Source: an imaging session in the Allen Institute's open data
# When a novice mouse stops working, inhibition in visual cortex changes hands

A mouse learning a visual task does not work steadily. This one licked, fidgeted and occasionally ran, and then sat motionless for up to nearly two minutes while chances to earn water went by. In those pauses, half of the inhibitory neurons recorded in its primary visual cortex quietened within a few seconds. About one in eleven did the opposite. These cells, most of them close to the brain's surface, climbed for some twenty seconds and stayed high until the mouse stirred.

The cortex had not lost sight of the screen meanwhile. Its inhibitory cells reported the orientation of a stationary pattern, and apparently the position of its bars, for many seconds without fading. The mouse's small movements also affected them differently depending on which way the bars ran, as would happen if each fidget shifted the eyes.

All measurements here come from one hour in one mouse. Published results are attributed, and the mechanisms are proposals.

## The circuit and the task

Inhibitory neurons in cortex form several families. Parvalbumin cells restrain the cell bodies of excitatory neurons, and somatostatin cells restrain their dendrites. VIP cells mainly inhibit somatostatin cells, which inhibit them in return. Neurogliaform cells, common near the surface, spread slow inhibition over the uppermost dendrites. Which family is active therefore affects which inputs an excitatory neuron can hear.

In this five-month-old female, the calcium indicator jGCaMP8s labelled inhibitory neurons regardless of family. A two-photon microscope followed 883 of them, about 11 times a second, in eight stacked planes 400 µm wide and 36 to 293 µm deep. This spans layer 1 and layer 2/3. Activity is given as ΔF/F, a cell's brightness above its baseline, after subtracting the glow of the surrounding axons and dendrites (the neuropil). Group names below describe activity, because the cells' molecular identities are unknown.

The mouse was in the first stage of change-detection training in which water depends on its response (Groblewski et al., 2020). A stationary grating of black and white bars filled the screen. It switched 272 times, typically about ten seconds apart, between vertical and horizontal (taking 0° as vertical, by convention). A lick within a second earned water, whereas licking early postponed the change. Thirteen changes came with free water: the first five, and one after every run of ten misses. The mouse caught 37% of the other 259, against about 15% expected from its spontaneous licking. Its hit rate fell from 52% in the first 26 minutes to 30% afterwards.

It ran for only 6% of the hour. It spent 15% at rest, meaning more than ten seconds since any lick or wheel movement. About half the hour went to what is here called working: licking and fidgeting in place. No pupil or eye measurements were available, so arousal and gaze can only be inferred.

## 1. A superficial minority comes on slowly during rest

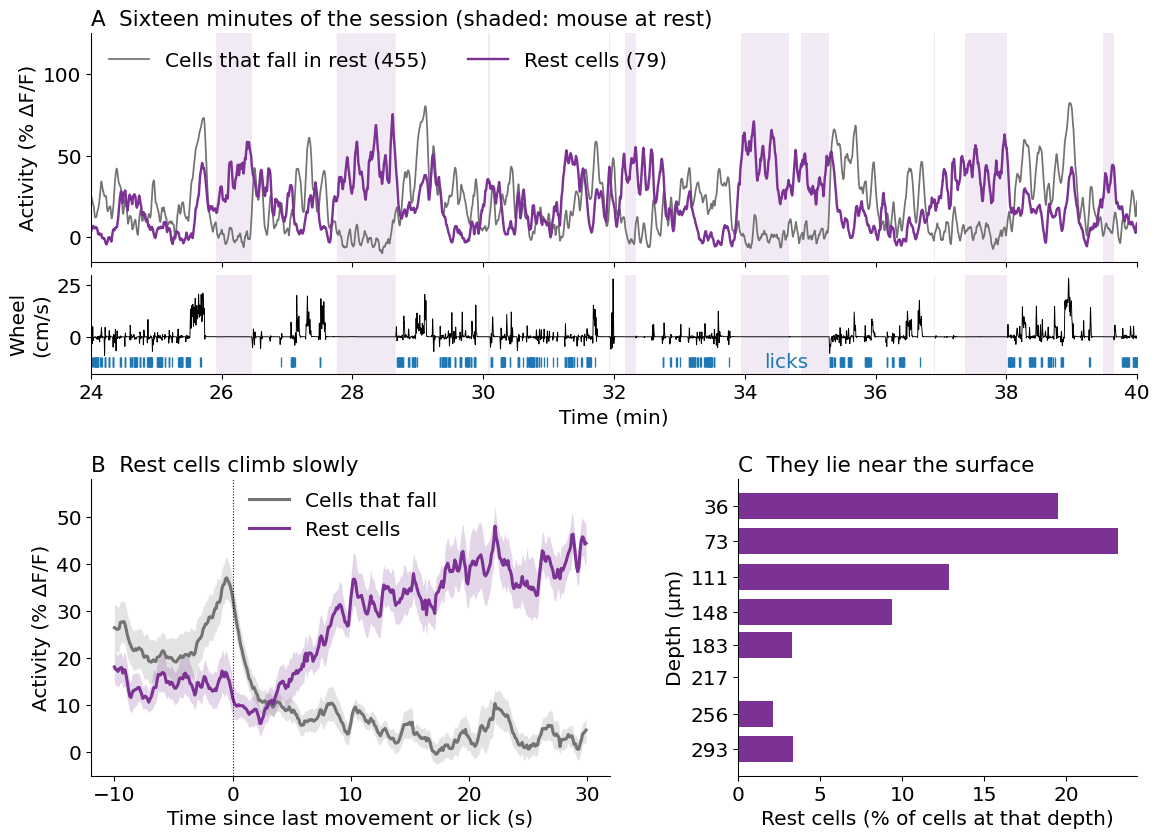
Compared with working, rest lowered the activity of 455 cells (52%), on average from 24% to 4% ΔF/F. It raised the activity of 109. In 79 of these, the "rest cells", the rise was clear even before neuropil subtraction. Their average went from 14% to 34% ΔF/F.

The two populations moved at different speeds (panel B; shaded bands in the figures are standard errors). The falling cells were halfway down 1.2 seconds after the last movement. Rest cells first dipped, then took about 8 seconds to get halfway up (95% interval, 5 to 9 seconds) and levelled off near 20 seconds. When the mouse moved again, usually just after a change of grating, they lost most of that gain within three seconds.

Rest cells made up 15% of the cells above 150 µm and only 2% of those below. Their share peaked at 23% in the plane at 73 µm.

The effect was dependable. Cells chosen from the other pauses rose in 17 of 18 long pauses. Their cell bodies brightened by 7% while the neuropil around them did not, which argues against a change in blood flow. Most rest came late in the hour, but the same cells stood out when late rest was compared only with late work.

These cells are not simple stillness detectors. Running also lifted 42 of the 79 above their working level, although the group reached only 24% ΔF/F. As a group they were quietest during work and the first seconds after it.

Bugeon et al. (2022) found that certain inhibitory subtypes in this area prefer the synchronised, low-arousal state. They include one neurogliaform subtype, a layer 1 VIP type and parvalbumin basket cells. Across subtypes, that preference went with expression of an inhibitory acetylcholine receptor. The depth of the rest cells makes the first two the better candidates. One guess is that their slow climb follows the waning of acetylcholine after activity stops, though that would not explain their rise during running. If they are neurogliaform cells, the uppermost dendrites, where feedback from other areas arrives, would gain a new source of inhibition as the animal disengages.

## 2. Rest cells foretell misses, but the visual signal still arrives

The mouse caught only 2 of 61 changes that came during rest. Across the session, it caught 57% of changes when the rest cells were in their lowest quarter of activity just beforehand, and 20% when they were in their highest quarter. Outside rest the gap narrowed, to 58% against 35%.

This does not show that they cause misses. On a scale where 0.5 is chance and 1 is perfect, the whole population's activity before a change predicted the outcome of held-out trials at 0.78. The mouse's recent licking, movement and rewards, together with elapsed time, did better, at 0.88. Adding the neurons brought no improvement.

Nor did rest shut out vision. The orientation on the screen could be read correctly from the population on all 54 trials sampled during rest. An ignored change even interrupted the rest cells: they dropped after 37 of 45 such changes, by 9 percentage points on average, without any wheel movement. Other cells and the neuropil dipped less. The lapse therefore probably lies in motivation or in downstream circuits, although the excitatory neurons that carry this area's output were not recorded.

## 3. A small, deeper group announces the change

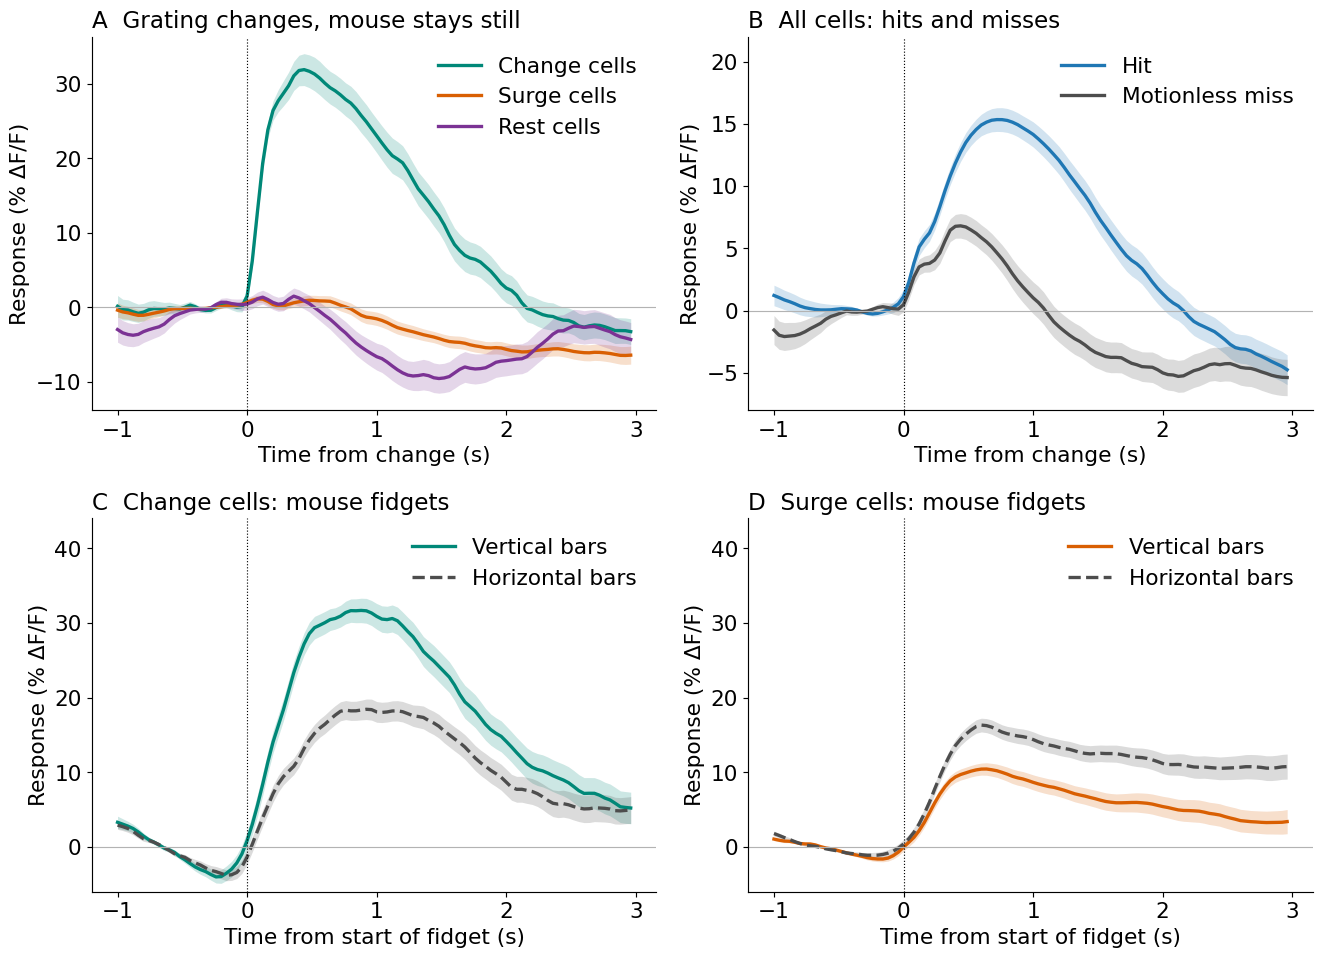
A change of grating excited 77% of all cells, or 61% under a harsher neuropil correction. Such shares grow with the number of trials, but part of that breadth came with the mouse's reaction. About 70% of cells responded across 65 hits, and only 40% across the 65 misses when the wheel stayed still. On those misses, 69% responded in the two deepest planes and 26% in the two shallowest.

One group of 63 cells that fluctuated together, the "change cells", stood out (panel A). They were 7% of the population but supplied 39% of its net response on motionless trials. Forty-five lay below 160 µm. They began to rise within about 50 milliseconds and gained about 30 points of ΔF/F, even during rest. Their first response was the same whether or not the mouse went on to lick: about 25 points by 150 milliseconds, on hits and motionless misses alike.

Hits and misses parted later (panel B). Between 0.3 and 0.8 seconds, the average cell gained 13 points on hits and 5 on motionless misses. By then the body was moving, since the wheel typically started 0.24 seconds after the change, well before the first lick at 0.54 seconds. Across cells, the pattern at the start of a spontaneous fidget resembled that on hits (correlation 0.68) more than that on motionless misses (0.26).

The likely sequence is a visual volley rising from the thalamus and layer 4, followed by a broad wave tied to action. The larger response on hits need not reflect better seeing.

## 4. The effect of a fidget depends on which way the bars run

Between changes, the mouse often rocked the wheel back and forth through about 3 cm, usually while licking. Across 259 such fidgets, 95% of cells rose above their level in the preceding still moment, by 16 points on average. That exceeds the 10 points evoked by an average grating change. Fidgets without licks worked about as well.

The change cells responded almost twice as strongly when the bars were vertical as when they were horizontal: 28 points against 15 (panel C). The difference had this sign in 58 of the 63 cells and was equally large early and late in the session (p = 0.002, counting each grating presentation once). The fidgets were of similar size under both gratings. The cells had no general liking for vertical bars either, responding to a newly shown vertical grating with 32 points and to a horizontal one with 35.

Eye movements offer an explanation. Head-fixed mice move their eyes mainly horizontally, and do so when they attempt to move their heads (Meyer et al., 2020). A horizontal shift sweeps vertical bars across the retina, but slides along horizontal bars and changes little. With vertical bars on the screen, each fidget may create a visual change of the mouse's own making. In keeping with this, the cells that responded most to real changes tended to show the largest vertical excess (correlation 0.45 across all cells).

This remains an inference, since the eyes were not measured. The difference was absent from the neuropil and survived harsher correction. However, it was not statistically reliable in uncorrected fluorescence, where the common movement signal dominates.

## 5. A large group surges slowly, with or without running

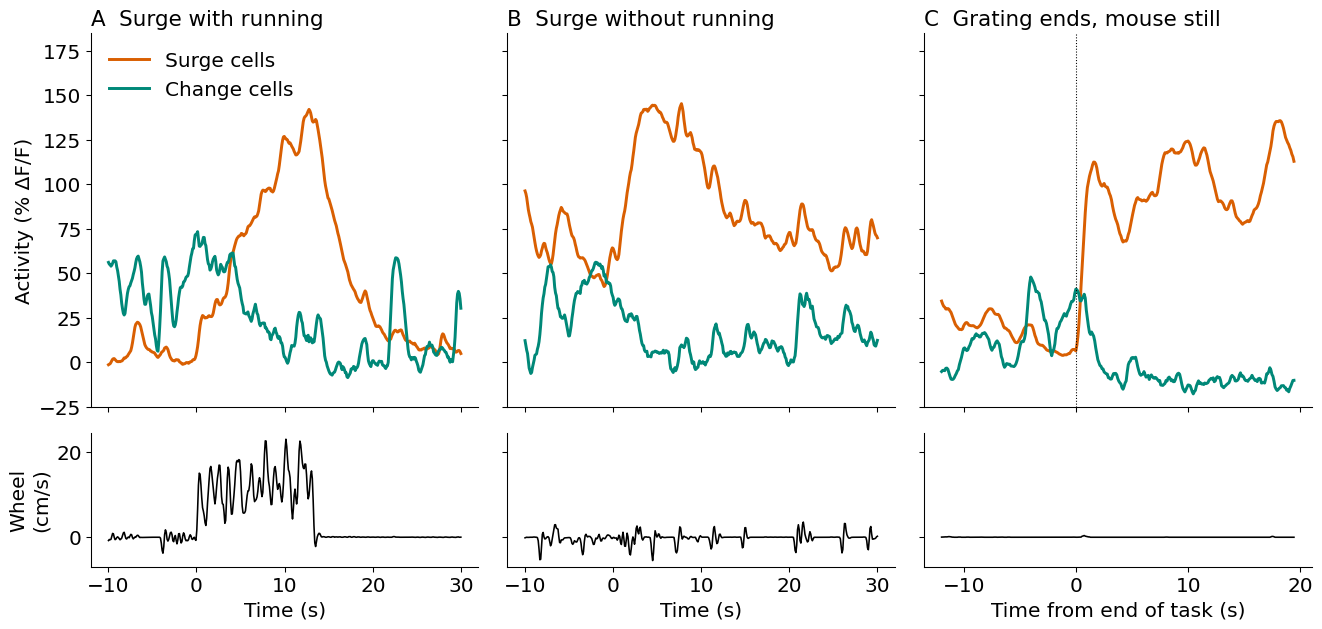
Another 173 cells, the "surge cells", were also grouped by their shared fluctuations, with an average pairwise correlation of 0.57. Most (84%) lay between 73 and 183 µm. Their fluctuations persisted for about 12 seconds, compared with under 2 seconds in the change cells. They averaged 2% ΔF/F at rest, 29% during work and 74% during running.

The group produced 35 large surges during the task, typically ten seconds long. Eleven involved no running, only licking and fidgeting, and some of these matched the running surges in height (panels A and B). Running is thus only one of the conditions that recruit these cells, and an internal arousal signal is the likely common cause.

Visual events seemed to push them down. After hits they rose briefly, by about 6 points, then fell from their earlier 31% to 17% ΔF/F for several seconds. After unrewarded licking they edged up from 34% to 39%. The fall looks like a reward signal, but they fell just as far after 20 changes that the working mouse missed, from 34% to 15%. The change itself is the simpler explanation, since similar lulls without a change lowered them by only about 5 points. They also gained less from fidgets under vertical bars than under horizontal ones, 10 points against 14, the reverse of the change cells (previous figure, panel D).

When the grating ended at the close of the task, the mouse stayed still, yet the surge cells leapt from 16% to 101% ΔF/F and remained high for the last 20 seconds of recording (panel C). All but one of the 173 rose, while the other cells went from 11% to 34% on average. This happened only once, and the surge cells had been mostly quiet before the first grating appeared. Surprise, or a change in screen brightness, may therefore have contributed as much as release from the stimulus.

VIP cells are known to be driven by locomotion and suppressed by high-contrast gratings, which excite somatostatin cells (Millman et al., 2020). It is tempting to see the surge cells as rich in VIP cells and the change cells as their somatostatin opponents. Two observations urge caution. The sizes of the two groups' responses were unrelated from one fidget to the next (correlation −0.03), so they did not act as a simple seesaw. Also, reward activated most VIP cells in an auditory task (Szadai et al., 2022), whereas most surge cells were lower in the seconds after a hit. Here, though, every reward came with a grating change that could mask such a response.

## 6. Inhibitory cells keep reporting where the bars are

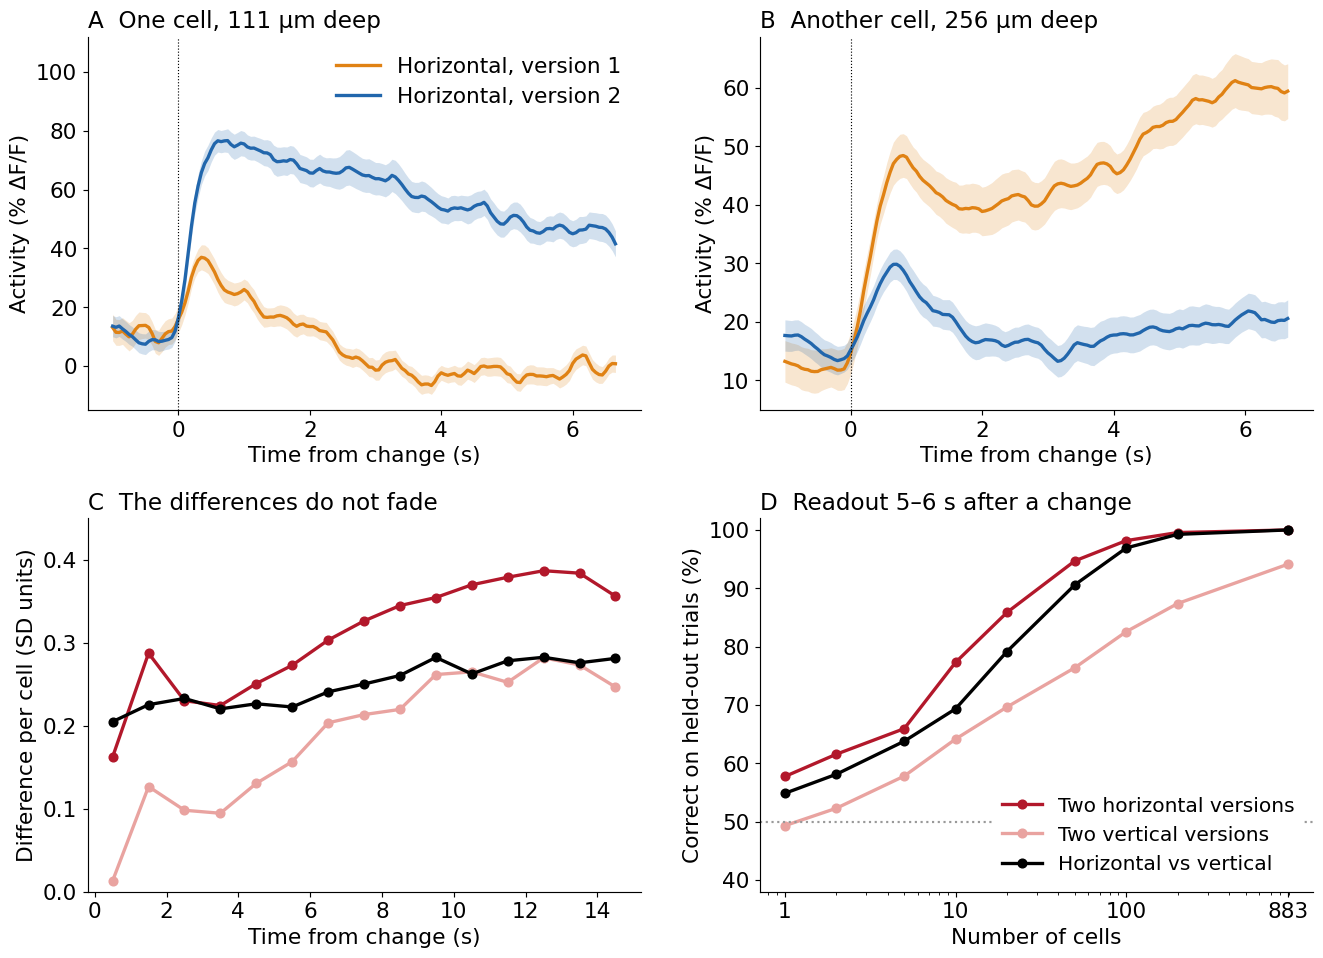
Each orientation came in two versions, rotated 180 degrees from each other. Given the published design, with a black–white edge at the screen's centre, this should swap the black and white bars. The distinction was irrelevant to reward. Inhibitory cells are often thought to pool many excitatory neighbours, which should blur such detail.

Yet three to seven seconds after a change, 44% of cells distinguished the two horizontal versions, with movement, licking and reward taken into account. Of these, 205 preferred one version and 180 the other; with shifted trial labels, at most one cell passed. Panels A and B show two strong examples. The share rose from 31% in the shallowest planes to 59% in the deepest. Neighbours within 50 µm agreed in preference only 54% of the time, so the signal belongs largely to individual cells.

A similar share, 49%, distinguished horizontal from vertical. That preference was lopsided: 368 cells favoured horizontal bars and 67 vertical. The neuropil favoured horizontal bars almost everywhere too, so this partly reflects a shift shared across the local circuit.

These signals did not adapt away. On long presentations, the difference between the horizontal versions peaked at 1 to 2 seconds, dipped, and by 13 to 15 seconds stood about 30% above that early peak (panel C). Slow calcium build-up or the mouse's changing state may account for some of that growth, since two-thirds of these presentations began with a hit. Orientation was still read correctly in all 20 presentations that lasted 30 seconds.

Few cells were needed (panel D). From one second of activity, 50 randomly chosen cells identified the horizontal version on 95% of held-out trials and the orientation on 91%. The full population made no errors on either.

The vertical versions were harder to separate. Only 25% of cells distinguished them, and 50 cells reached 76%. Horizontal eye movements would blur exactly this distinction, but the evidence is mixed: the vertical signal tended to be larger during rest, yet was no larger when the mouse merely kept still for a few seconds. The cells' receptive fields might simply have straddled the vertical edges less favourably.

The probable mechanism is that each cell draws on an unequal mix of inputs preferring light or dark at its spot in the visual field. Small eye movements may keep those inputs refreshed. Under a stationary scene, inhibition would then carry a lasting, spatially detailed imprint of that scene.

## 7. Shared activity changes gradually with depth

A single shared fluctuation accounted for 29% of the population's variance, and the average pair of cells correlated at 0.24. Separation along the cortical surface mattered little. Within a plane, close neighbours correlated at 0.31 and cells 200 to 260 µm apart at 0.29. Depth mattered more, but gradually, and adjacent planes still correlated at 0.28. Cells 200 to 260 µm apart in depth correlated at 0.15. Such pairs come from the top and bottom planes, where cells equally far apart sideways reached only 0.22, so depth itself cost about a third. Harsher neuropil correction preserved this contrast, and the pattern of correlations was stable between the two halves of the hour (0.86).

The behavioural state was easy to read. Twenty random cells told rest from work in 83% of held-out seconds, and 100 cells in 92%.

The three named groups hold about a third of the cells and are landmarks in a continuum, with no sharp gaps around them. Their overlapping order in depth is nevertheless clear: rest cells uppermost, surge cells in the middle and change cells deepest. This probably reflects both the layering of inhibitory families and the layering of their inputs, with modulatory and feedback signals arriving near the surface and visual drive from below. Average inhibitory activity hides this arrangement. When the mouse stops working the average falls, even as one superficial group more than doubles its signal.

